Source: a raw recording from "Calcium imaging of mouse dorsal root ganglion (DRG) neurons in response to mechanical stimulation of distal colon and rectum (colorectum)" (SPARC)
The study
The authors remove the mouse colorectum with its spinal nerves and T12 to S1 DRGs still attached, keep it in Krebs solution at 32–34°C, stimulate the colorectum mechanically and then chemically, and image the ganglia to find which neurons respond and where they lie.

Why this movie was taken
It is one of many recordings made across ganglia, animals and stimuli, not chosen for what it shows. It is an L1 DRG from a 15.7-week female, saline group. The stimulus, inferred from the file name, is probably graded colorectal distension (15 to 60 mmHg steps); onset times are not recorded. VGLUT2 sensory neurons express GCaMP6f (brighter when calcium rises); only a small share of a ganglion's neurons serve the colon. Top: widefield fluorescence, reduced in size. Bottom: same field, aligned, showing each spot's rise over baseline relative to its surroundings (black none, white 4%), lightly smoothed; it hides whole-field changes, and focus shifts, movement, debris or dust can light it up. 175 frames, 0 to 34.8 s, one in 12 of 2100 kept, so brief events may be missed. The record's frame rate does not fit this file; scale unknown.

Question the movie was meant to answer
Do any neurons in this ganglion change their calcium signal during the recording, and if so, which, when and for how long?

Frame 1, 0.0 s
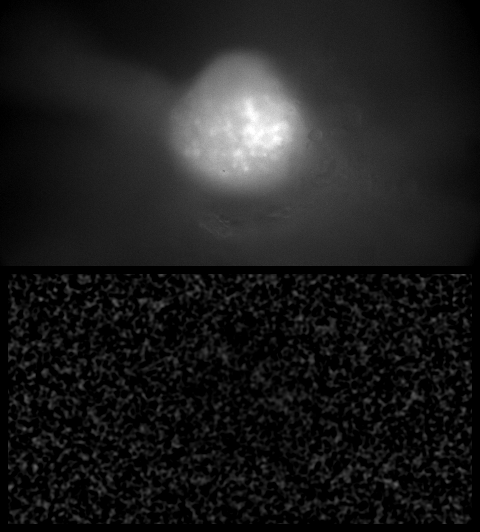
This L1 dorsal root ganglion is a cluster of sensory neuron cell bodies, each normally sending one axon branch to the periphery and another into the spinal cord. The faint band running off one flank of the ganglion is probably its attached nerve or root. L1 lies in the thoracolumbar range that, in mouse, carries part of the colon's sensory supply through the splanchnic nerves, and only a few of its neurons are expected to serve the colorectum. When distension stretches their endings, mechanically gated channels should depolarise them. Spikes that reach the cell body open voltage-gated calcium channels, and GCaMP6f should brighten within a fraction of a second and fade more slowly once firing stops. The recording asks which cell bodies do this.

At the start, the VGLUT2 neurons show resting GCaMP6f fluorescence, with a bright, lumpy group of cell bodies on one side of the ganglion and a smoother, blurred region that probably lies out of focus. That brightness need not mean activity, since reporter expression, depth and overlapping cells also set it. The change map holds only fine speckle, as strong outside the ganglion as within it, so no neuron stands above its baseline yet.

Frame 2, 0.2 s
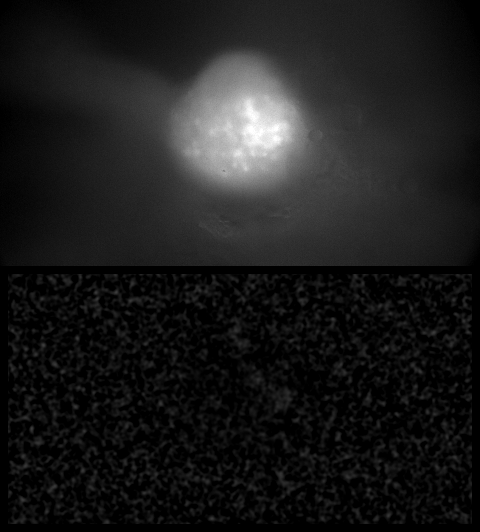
No VGLUT2 neuron shows a convincing calcium response over these 0.2 s. The only hint is a faint, diffuse rise over the bright group of cell bodies, with a weaker smudge toward the blurred end of the ganglion, both barely above the background speckle. A firing neuron should brighten as a compact spot the size of its cell body, because calcium entering through its voltage-gated channels stays within that cell. This haze has no such outline and spans a patch of the brightest tissue.

The group's GCaMP6f fluorescence does not increase between these two moments, and the haze is only about 0.3% above baseline. It was probably there at the start too, hidden by the stronger speckle of the first frame, so it is not an onset. Weak activity in neurons below the focal plane would also look blurred and cannot be excluded. Calcium entry during firing should make the patch strengthen from here; a steady or sinking level would not be a response.

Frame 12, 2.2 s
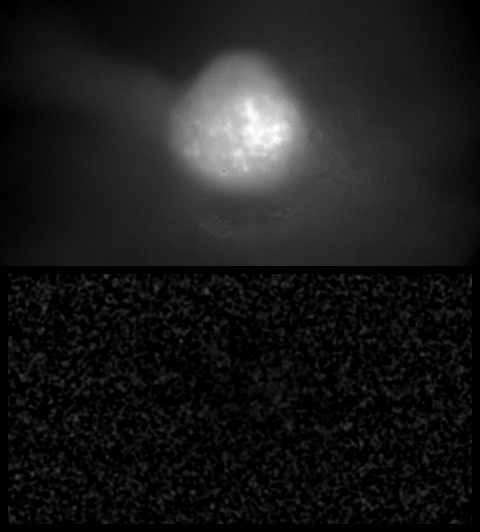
No VGLUT2 neuron shows a convincing calcium response by 2.2 s. The haze over the bright cell bodies does not build; it stays near 0.2 to 0.3% above baseline, so it fails as a response. What changes is the blurred end of the ganglion, where a smudge grows to about 0.4% at 1.6 to 1.8 s with a darker patch beside it, then is lost by 2.2 s. The smudge is about twice as wide as a cell body, and its dark partner would not follow from calcium entering a neuron. In the earlier preparation of this type, a single action potential raised GCaMP6f by more than 3% and the signal took 1 to 2 s to return (PMC6513768), so this change is both too weak and too short.

The cell bodies themselves do not shift with the smudge, so something local, perhaps loose tissue out of focus above the ganglion, probably passes across its glow. Either the distension has not begun, or it has not recruited a visible neuron; with no onset time, this quiet stretch cannot distinguish them.

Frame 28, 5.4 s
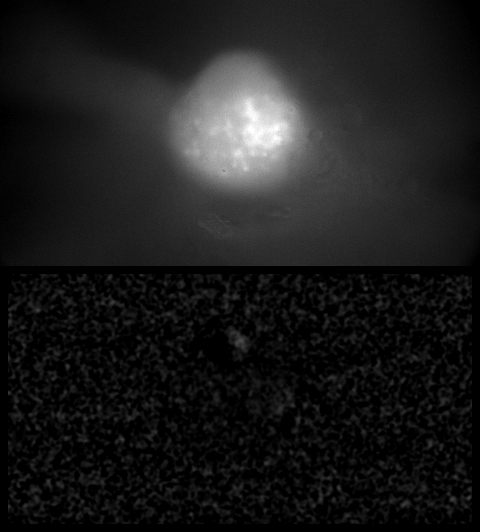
No VGLUT2 neuron shows a clear calcium response up to 5.4 s; something near the blurred end of the ganglion is more likely moving repeatedly. The smudge returns at 2.8 to 3.0 s, is almost gone by 3.2 s, reappears at 4.8 s and is strongest yet at 5.4 s, about 0.5% above baseline. A darker patch lies only on its nerve-facing side, while a faint haze over the bright cell bodies stays nearly steady. Calcium entering one cell body should brighten it without dimming its neighbour, and this smudge is about two cell bodies wide.

At 5.2 to 5.4 s the whole field, debris included, also shifts by a few hundredths of a cell diameter, but the smudges at 2.8 and 4.8 s come without such a step. The ganglion as a whole is therefore not rocking each time; a loose strand or droplet above it, stirred by bath flow, would fit better. Colonic contraction pulling on the nerve is less likely if this bath, like the earlier preparation's, contained nifedipine (PMC6513768), which should relax colonic muscle.

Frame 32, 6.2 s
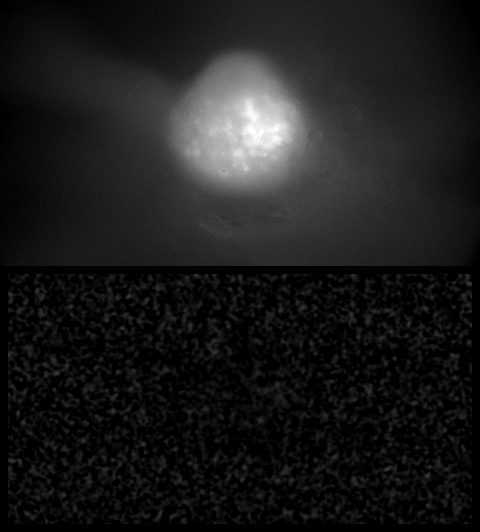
The whole field has settled back from a very small displacement, and no VGLUT2 neuron shows a convincing calcium response. The smudge at the blurred end holds until 5.6 s, nearly vanishes by 5.8 s and is gone at 6.0 s, and its dark partner disappears with it. Over the same moments the cell bodies and the debris outside the ganglion return together to their earlier positions, so the chamber or the microscope moved rather than the ganglion alone. By 6.2 s the pattern hints at reversing, with a very faint rise on the nerve-facing side and a darker area where the smudge was. GCaMP6f fading in one firing cell body would not brighten the neighbouring spot, although the reversal is barely above the speckle.

A weak haze lingers over the bright cell bodies after the smudge has gone, so the two are separate. It still has no cell-sized outline; weak activity in overlapping neurons cannot be excluded.

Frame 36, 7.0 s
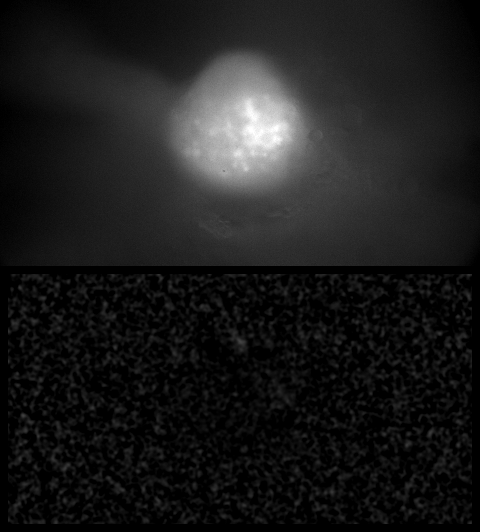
One small spot among the dimmer cell bodies on the nerve side of the ganglion brightens for the first time, reaching about 0.5% above baseline at 6.6 s and weaker by 7.0 s. It is as small as a cell body and has no dark partner, so slow or weak calcium entry in that neuron is possible, but at this size it is only a candidate. An identified spike in this kind of preparation gave more than 3% (PMC6513768).

Elsewhere the blurred end keeps exchanging brightness with its nerve-facing side. The nerve-side rise is clearer at 6.4 s, vanishes at 6.6 s, and by 6.8 to 7.0 s the smudge with its dark patch is back. The cell bodies do not shift with these swings, so the ganglion is not rocking as a whole; loose material above its blurred end, moved by bath flow, is more likely. The haze over the bright cell bodies persists without a cell-sized outline.

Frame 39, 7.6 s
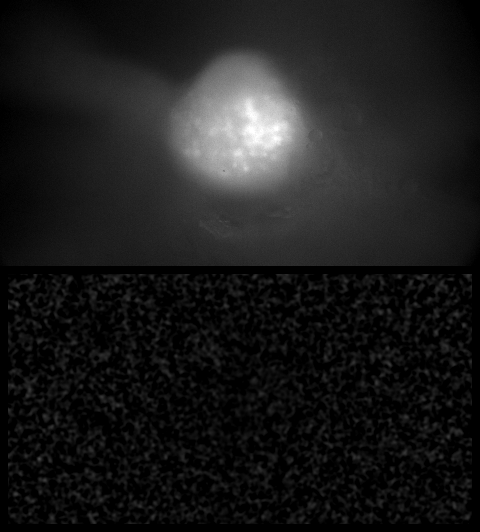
The blurred end of the ganglion reverses its brightness pattern again, and no VGLUT2 neuron shows a convincing calcium response. The smudge drops almost to the speckle by 7.2 s. At 7.4 to 7.6 s a faint, broad rise lies on the nerve-facing side instead, with the former smudge area dark. A loss within 0.2 s is too quick for a DRG cell body, where GCaMP6f has been seen to take 1 to 2 s to return to baseline (PMC6513768). The cell bodies stay in place while this happens, so a structure lying over the blurred end probably moves, not the ganglion.

The spot among the dimmer cell bodies remains weakly raised, and a second cell-sized spot begins to show at the nerve-facing margin, at about 0.4% by 7.2 s. Both are near the noise. The haze over the bright cell bodies weakens slightly without resolving into single cells.

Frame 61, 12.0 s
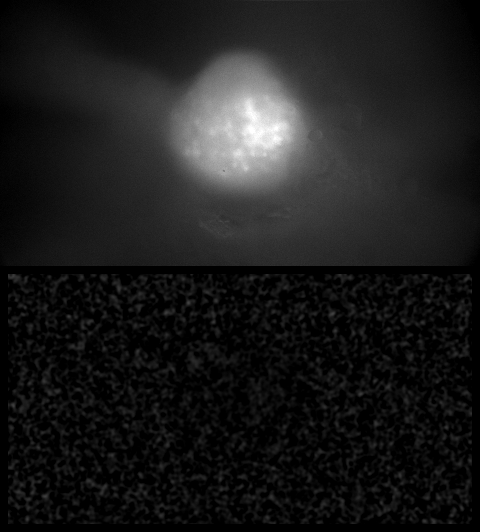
Two cell-sized spots stay brighter than baseline for seconds between 7.6 and 12.0 s, the best candidates so far for calcium rises in single VGLUT2 neurons. One, at the nerve-facing margin, climbs to 0.5 to 0.6% and holds from 8.8 to 10.4 s, dips to about 0.3% near 11.2 s and recovers by 12.0 s. The other, among the dimmer cell bodies nearby, peaks at 8.2 and 9.6 s at a similar level. Neither has the dark partner seen with the smudge, and the movement of the cell bodies does not account for them. Their slow, weak course resembles low-rate firing or a drifting calcium level more than a burst, and a cell partly out of focus would look fainter still. The margin spot lies on a steep edge, so it is the less secure.

The smudge at the blurred end returns weakly at 7.8 to 8.0 and 8.6 s, and faint nerve-side rises follow at 10.6 and 12.0 s. The bright cell bodies keep their resting pattern.

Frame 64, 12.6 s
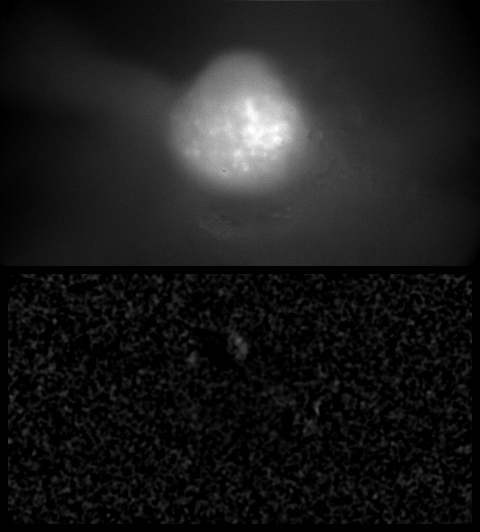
The blurred end of the ganglion swings strongly again while the margin spot, a possible calcium signal in one neuron, reaches its highest level. At 12.2 s only a faint nerve-side rise and that spot show. By 12.4 s a weak smudge returns, and by 12.6 s it is a brighter, elongated patch with a dark area beside it toward the nerve. The small spot beyond the dark area, now about 0.6% above baseline, was already bright before the smudge came back, so the swing did not create it, though it may be exaggerating it.

At the same moment a thin arc lights up just off the opposite flank, at a ring-like object outside the ganglion where no cell body is apparent. Its timing ties the smudge to movement of material outside the neurons. The cell bodies do not move with it, so a common current in the bath, stirring loose tissue at both places, is the likelier driver.

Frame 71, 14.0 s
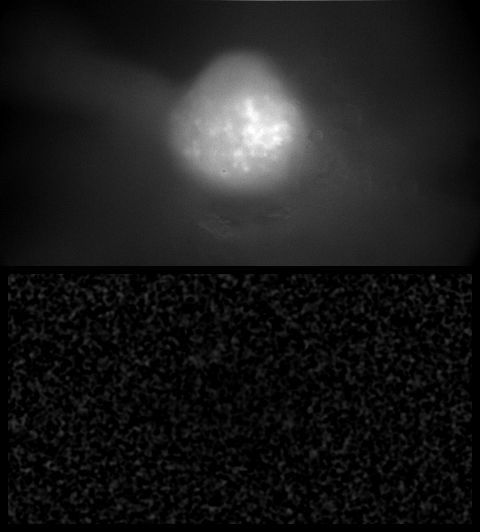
The margin spot outlasts the swing, which supports a fading calcium signal in one neuron better than anything so far. The smudge, its dark partner and the arc outside the ganglion persist at 12.8 s. At 13.0 s the arc is lost and the smudge and dark patch fade together, almost gone by 13.2 s. The margin spot falls more slowly, from about 0.6% at 12.8 s to 0.4% at 13.2 s, and is still near 0.4% at 14.0 s. A fall over a second or more suits a cell body clearing calcium; in similar neurons GCaMP6f returned to baseline in 1 to 2 s (PMC6513768). The rise is several times smaller than one spike produced there, so a deep or blurred cell, or drift of the steep edge, remains possible.

The spot among the dimmer cell bodies is also still slightly raised, at about 0.3%. At 14.0 s a faint rise returns on the nerve-facing side. The haze over the bright cell bodies has sunk to about half its level at 12.6 s.

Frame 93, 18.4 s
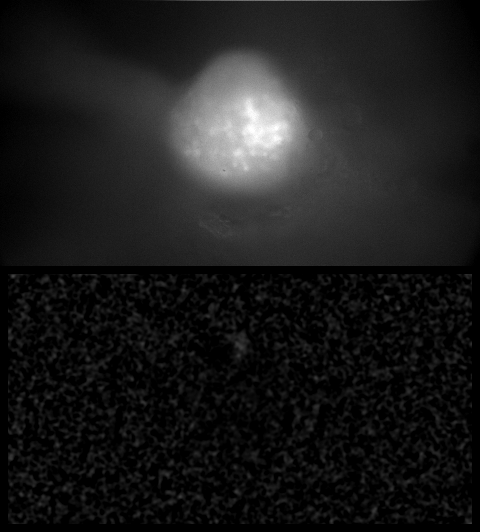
Both candidate neurons return to baseline in this stretch, while the blurred end keeps swinging. The margin spot fades from about 0.4% to 0.1% by 15 s and flickers up to 0.3 to 0.4% near 16.2 s; the spot among the dimmer cell bodies is at baseline by 16 s and stays there. A slow rise and a slow fall in a cell-sized area are what a modest calcium change would leave, although the stimulus times needed to link them to distension are missing.

The smudge with its dark partner appears at 15.4 s, drops out at 15.8 s, comes back stronger at 16.4 s, about 0.5%, and gives way at 17.0 to 17.4 s to a nerve-side rise. It is back from 17.8 to 18.4 s. These exchanges take about a second or two and do not move the cell bodies, so they are not the ganglion rocking. At 18.4 s the whole field does jump, by roughly a twentieth of a cell diameter, and debris jumps with it.

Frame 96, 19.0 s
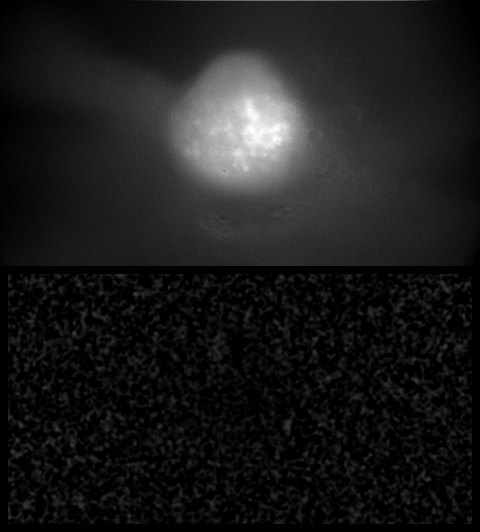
The blurred end of the ganglion reverses once more, and no VGLUT2 neuron shows a convincing calcium response. The smudge and its dark partner are strong at 18.4 to 18.6 s, lost in the speckle by 18.8 s, and replaced at 19.0 s by a faint nerve-side rise with a darker area where the smudge was. A cell body filled with calcium would still be bright 0.2 s after its peak, and its fading would not push that spot below baseline while its neighbour brightens. The whole-field jump at 18.4 s is over by 18.6 s, yet the smudge remains, so the jump alone does not explain it.

One small spot stands out at 19.0 s on the flank away from the nerve, about 0.4%. It could pass for a cell body, but it brightens together with the nerve-side rise, as it does faintly at 17.2 s, and so probably belongs to the same moving material. The two earlier candidate spots are quiet.

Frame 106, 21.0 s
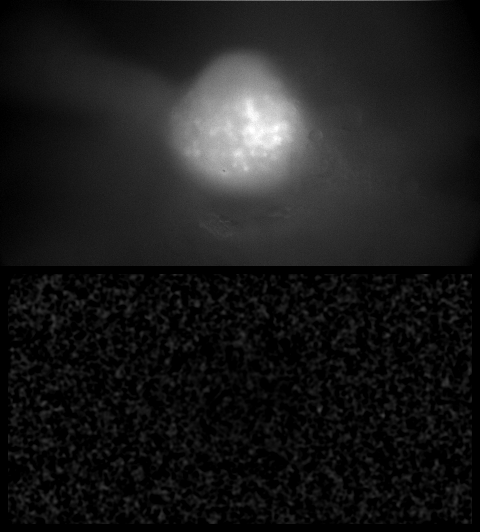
No VGLUT2 neuron shows a convincing calcium response between 19.0 and 21.0 s. The flank spot does not behave like a single firing cell: it stays visible at about 0.3 to 0.4% to 19.4 s, weakens, and returns near 20.2 s, each time together with the faint nerve-side rise. Both are then replaced at 20.6 to 20.8 s by the smudge at the blurred end, with a dark patch beside it, weaker than before at about 0.3%. The exchange between these places therefore continues through this spell rather than stopping.

The spot among the dimmer cell bodies, flat since 16 s, begins to lift again at 20.6 to 20.8 s, to about 0.3%. That is a possible second calcium rise in the same neuron, still near the noise. A tiny point at 21.0 s lies beside the ring-like object outside the ganglion, where no neuron is apparent, so it is not a response. The bright cell bodies keep their resting GCaMP6f pattern.

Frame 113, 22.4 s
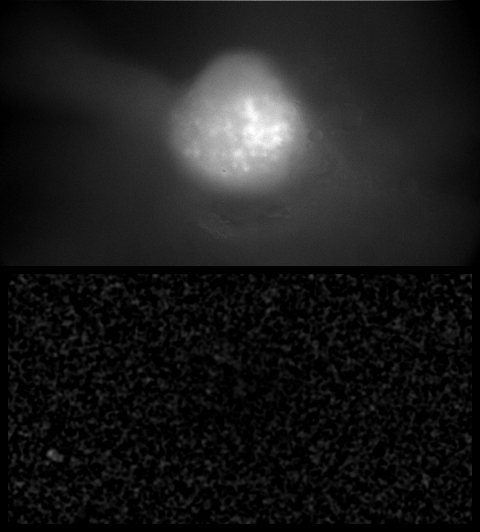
The spot among the dimmer cell bodies brightens again, the clearest event inside the ganglion here: it reaches nearly 0.6% at 22.0 to 22.2 s. It occupies the same cell-sized place as at 6.6 to 9.6 s and has no dark partner, which makes one neuron with a repeating weak calcium rise the simplest reading. The rise is far below the more than 3% reported for a single spike in a similar preparation (PMC6513768), so either the cell is deep or its calcium only drifts slightly.

A brighter spot lies far outside the ganglion, below the nerve, where no neuron is apparent. It enters from the edge of the field at about 21.4 s, moves inward as a short streak through 21.8 s, and is most compact at 22.2 to 22.4 s. This is a particle carried by the bath, and shows that fluid is moving around the preparation. The nerve-facing side is faintly raised at 22.2 to 22.4 s, and the bright cell bodies keep their resting pattern.

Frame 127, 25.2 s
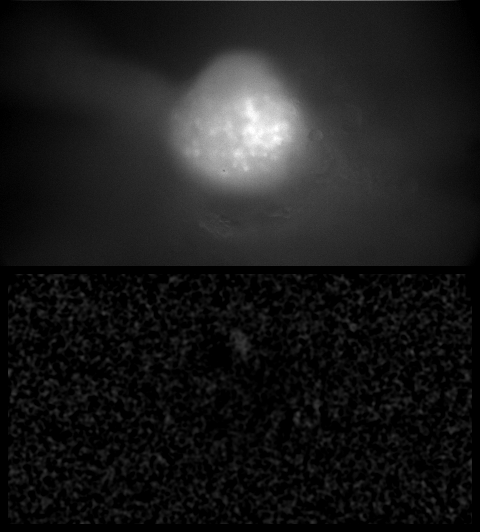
The candidate neuron among the dimmer cell bodies stays raised through most of this stretch, mostly between 0.2 and 0.5%, with peaks near 23.0, 24.2 and 25.0 s. A raised level with small peaks would fit low-rate firing, in which calcium does not clear between spikes, but the peaks are close to noise.

At 23.4 to 23.8 s the nerve-facing side brightens while the blurred end darkens, the strongest such swing so far at about 0.5%. Both are lost in the speckle at 24.2 s, and by 25.2 s the arrangement has reversed. The flank spot peaks with the first half, near 0.7% at 23.6 s, and fades with it, as it has before, so it belongs to the swing and not to a separate marginal neuron. At 25.2 s faint spots appear around the ring-like object outside the ganglion. The cell bodies do not move in step, which again points to loose material in the current. The distant particle is gone by 22.8 s.

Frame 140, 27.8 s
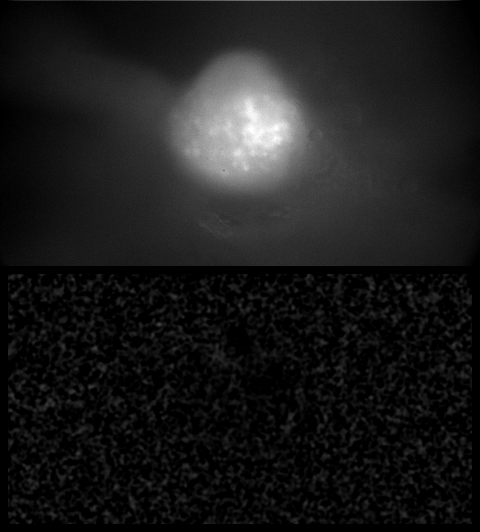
The whole field drifts by up to about a twentieth of a cell diameter after 25.2 s, debris outside the ganglion included, and stays displaced to 27.8 s. The chamber or microscope has probably moved slightly, rather than the ganglion being tugged. The smudge at the blurred end and the faint spots on the opposite flank are lost by 25.6 s, so this larger shift does not by itself light them up. A weak nerve-side rise with a dark area at the blurred end appears at 27.6 to 27.8 s.

The candidate neuron among the dimmer cell bodies remains slightly raised until about 27.6 s, peaking near 0.4% at 27.4 s. The bright group looks darker in the change map because its fluorescence has been falling gradually since the start, fastest in the first seconds, and is now about 1.9% down. GCaMP6f bleaching or a slowly dimming lamp would do this; the dimmer cell bodies and the background have fallen too, by about 1.5%. Neurons recruited by distension should instead brighten.

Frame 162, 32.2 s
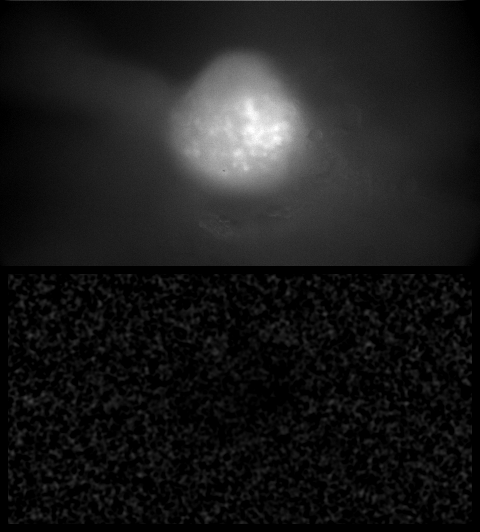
The candidate neuron among the dimmer cell bodies falls back: it drops to baseline at 28.2 s, flickers up near 28.8 s, and is close to baseline by 29.6 s. Its second raised period has therefore lasted about 8 s, much as the first did, and no other cell body shows a convincing calcium rise between 27.8 and 32.2 s.

The nerve-side rise is lost by 28.6 s. At 29.0 to 29.4 s the smudge is back at the blurred end with its dark partner, and both are gone by 30.0 s. The nerve side then brightens faintly at 31.2 and 32.0 s, the second time with the blurred end dark, so the swings continue. The whole field returns most of the way to its earlier position between 29.6 and 30.0 s without changing that rhythm. The bright cell bodies go on dimming slowly and together, as expected of bleaching or lamp drift; if distension is under way, it has not visibly recruited them.

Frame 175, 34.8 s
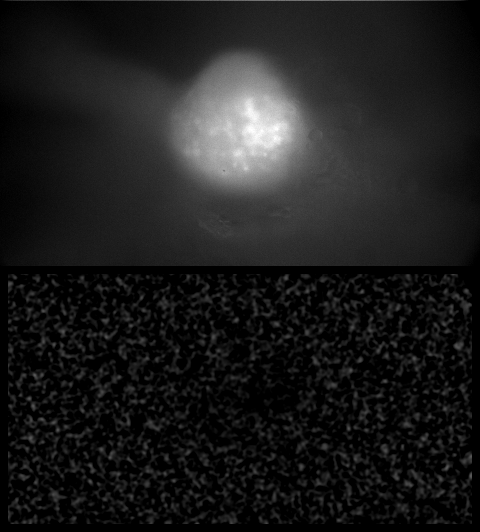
No VGLUT2 neuron shows a convincing calcium response from 32.2 to 34.8 s, and both candidate spots stay near baseline. The blurred end swings to the close: its nerve-facing side brightens at 32.6 to 33.2 s while it darkens, the two exchange at 33.6 s, and a faint nerve-side rise is back at 34.2 s. The flank spot again rises with the nerve side, at 32.8 s, so it is part of the swing. The stronger speckle at 34.8 s covers the whole field, as in the first frame, and is noise. The bright cell bodies end about 2.3% dimmer than they began, the result of a slow decline over the whole recording.

Across the recording, two neurons are tentative responders: one among the dimmer cell bodies, raised at about 6 to 15 s and 20.5 to 29 s, and one at the nerve-facing margin, at about 7 to 15 s. Both changes are below 1%, and neither can be tied to distension. Deep or very weak activity elsewhere could be missed.

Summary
Distension should open mechanically gated channels in colonic sensory endings. Spikes reaching the cell body would then let calcium in and brighten GCaMP6f in single, cell-sized spots. In an earlier preparation of this type one spike gave more than 3%, returning in 1 to 2 s (PMC6513768). No VGLUT2 neuron in this L1 ganglion does that visibly between 0 and 34.8 s. In two other ganglia of this dataset, recorded during probable or named distension, single cells rise by about 5 to 13%.

Two weak, cell-sized rises do occur. A spot among the dimmer cell bodies is raised at about 6 to 15 s and 20.5 to 29 s, and one at the nerve-facing margin at about 7 to 15 s, both peaking near 0.6%.

The larger changes are not calcium. The blurred end and the area on its nerve side exchange brightness throughout, most strongly at 5.4, 12.8, 16.4, 23.6 and 32.8 to 33.6 s, joined by fringes on the far flank. The cell bodies do not move with these exchanges, so material near the ganglion's surface probably sways. A particle crosses the bath at 21.4 to 22.6 s. The bright cell bodies dim by 2.3% from start to end.

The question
Probably none responds strongly; perhaps two change weakly. After small movements are removed, these two spots show the largest slow changes in the ganglion. The same two places also fluctuate when this ganglion is recorded during mucosal shear, so I read them as ongoing slow calcium changes in two neurons, not a distension response. My confidence is moderate for the spot among the dimmer cells and low for the one on the steep margin.

Firing between the kept frames and weak or deep activity remain possible. Without stimulus times, the quiet cannot show that these neurons are insensitive to distension.

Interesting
1. One neuron appears to rise twice, for about 8 s each time. Low-rate spontaneous firing, slow calcium release from stores, or a blurred cell over- or underlying another could explain it. Analysing all 2100 frames for single-spike steps, then blocking sodium channels, would separate firing from slow calcium drift.

2. The exchanges at the blurred end recur in the shear recording with the same shape and place, so they belong to this preparation and not to distension. Loose tissue or a droplet stirred by flow is likeliest. Colonic contraction is less likely if nifedipine was in the bath, as in the earlier preparation (PMC6513768). Pausing the perfusion would test this.

3. Resting GCaMP6f is much brighter in one group of cell bodies. They could express more reporter, hold more resting calcium, or simply lie in focus. The pattern is clear, its cause is not. Optical sectioning with a calcium-independent fluorophore and subtype staining would test this.

